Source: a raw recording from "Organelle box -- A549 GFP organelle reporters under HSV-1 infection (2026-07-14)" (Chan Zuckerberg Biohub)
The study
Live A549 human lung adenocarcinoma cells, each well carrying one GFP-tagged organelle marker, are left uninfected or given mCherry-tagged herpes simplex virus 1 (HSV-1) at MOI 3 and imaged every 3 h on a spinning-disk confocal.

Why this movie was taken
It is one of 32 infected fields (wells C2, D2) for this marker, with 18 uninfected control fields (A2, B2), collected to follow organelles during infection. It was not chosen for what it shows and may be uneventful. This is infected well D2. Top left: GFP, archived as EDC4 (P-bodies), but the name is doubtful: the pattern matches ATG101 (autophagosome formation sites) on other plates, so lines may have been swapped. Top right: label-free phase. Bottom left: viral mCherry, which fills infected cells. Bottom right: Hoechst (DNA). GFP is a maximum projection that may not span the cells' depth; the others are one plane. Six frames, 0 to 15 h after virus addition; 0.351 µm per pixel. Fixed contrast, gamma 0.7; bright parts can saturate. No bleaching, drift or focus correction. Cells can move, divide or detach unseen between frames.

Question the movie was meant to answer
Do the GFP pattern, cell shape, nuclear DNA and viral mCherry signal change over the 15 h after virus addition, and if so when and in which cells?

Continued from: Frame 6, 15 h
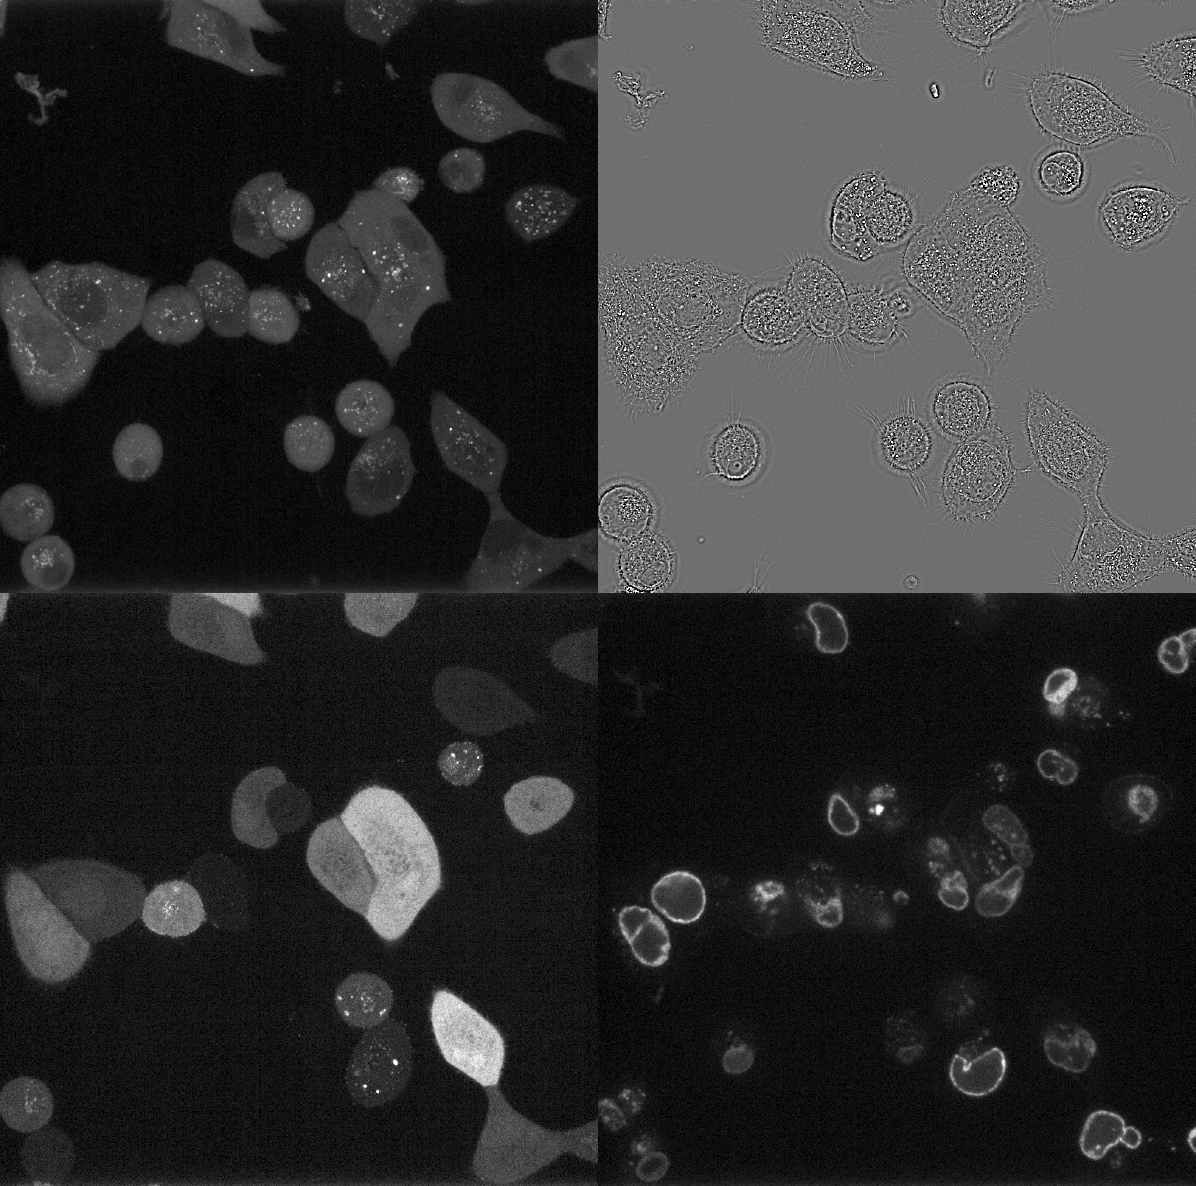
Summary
HSV-1 brings its DNA to the nucleus, expresses viral genes and builds replication compartments that displace host chromatin. In this field those steps are badly out of step between cells. At 0 h the A549 cells were spread in islands with textured nuclei and no mCherry. By 3 h many had rounded or contracted, before any reporter was detectable; uninfected cells spread further instead, so an early effect of virus or inoculum is likely. At 6 h a minority expressed mCherry and chromatin began collecting at nuclear rims. By 9 h rims were widespread, and two adjoining infected cells had apparently fused into one with both sets of nuclei. Expression rose and recruited further cells through 15 h, while some early starters levelled off. Late starters could overtake early ones: the lower cell of the left-hand pair was dark at 9 h, weak at 12 h and brighter than its partner at 15 h. A few cells never showed clear mCherry. GFP puncta persisted but lost over half their brightness. Slow primary infection and spread between neighbours cannot be separated here.

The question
Yes for all four, with different links to the reporter. Viral mCherry is absent at 0 and 3 h, first seen at 6 h in a minority, then stronger and in more cells at 9, 12 and 15 h. Nuclear DNA changes from textured to rimmed around cleared interiors, starting at 6 h and plain at 9–15 h, mainly in mCherry-positive cells but sometimes while the reporter is barely visible; three uninfected fields show no such clearing. Cell shape changes by 3 h, and the area covered by cells falls 46% by 15 h, against a 23–53% rise without virus. Yet rounding reverses in some cells and occurs in dark ones, so it does not track the reporter cell by cell. GFP keeps its punctate pattern, but punctum brightness falls 56%, mostly by 6 h, and diffuse GFP about 40%, against changes of −17 to +5% in uninfected fields. The punctum loss recurs in two other infected fields (52% and 43%). Bleaching alone therefore does not explain it, though rounding may contribute, and the marker's identity is uncertain.

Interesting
1. Two infected cells apparently merged between 6 and 9 h: about 620 and 400 µm² became one 1,000 µm² cell, while a third neighbour kept its border to 15 h. HSV-1 entry glycoproteins can fuse cells, but large-scale syncytia did not form here. The merged cell became one of the strongest expressers, so its brightness is not that of a single infected cell. Fairly confident in the merger, low in its trigger. Test: image every 10 min with a membrane dye, and with gB blocked.

2. Chromatin margination and reporter level separate. The lower-island cell has a striking rim at 9–15 h but only weak, focal mCherry. DNA replication may proceed while expression of the tagged protein lags or the protein is sequestered. Moderate confidence in the mismatch, low in its cause. Test: stain ICP8 and a late protein, and repeat with a viral polymerase inhibitor.

3. GFP puncta fade in positive and dark cells alike, beginning before mCherry appears. Virion-delivered vhs, which in fibroblasts removes about 30% of cellular mRNA per hour (PMC7925104), could cut synthesis of the tagged protein early; cell-shape change could also contribute. Confident that the fading belongs to infected wells, low in the mechanism. Test: measure whole-cell GFP in z-stacks with vhs-null virus.

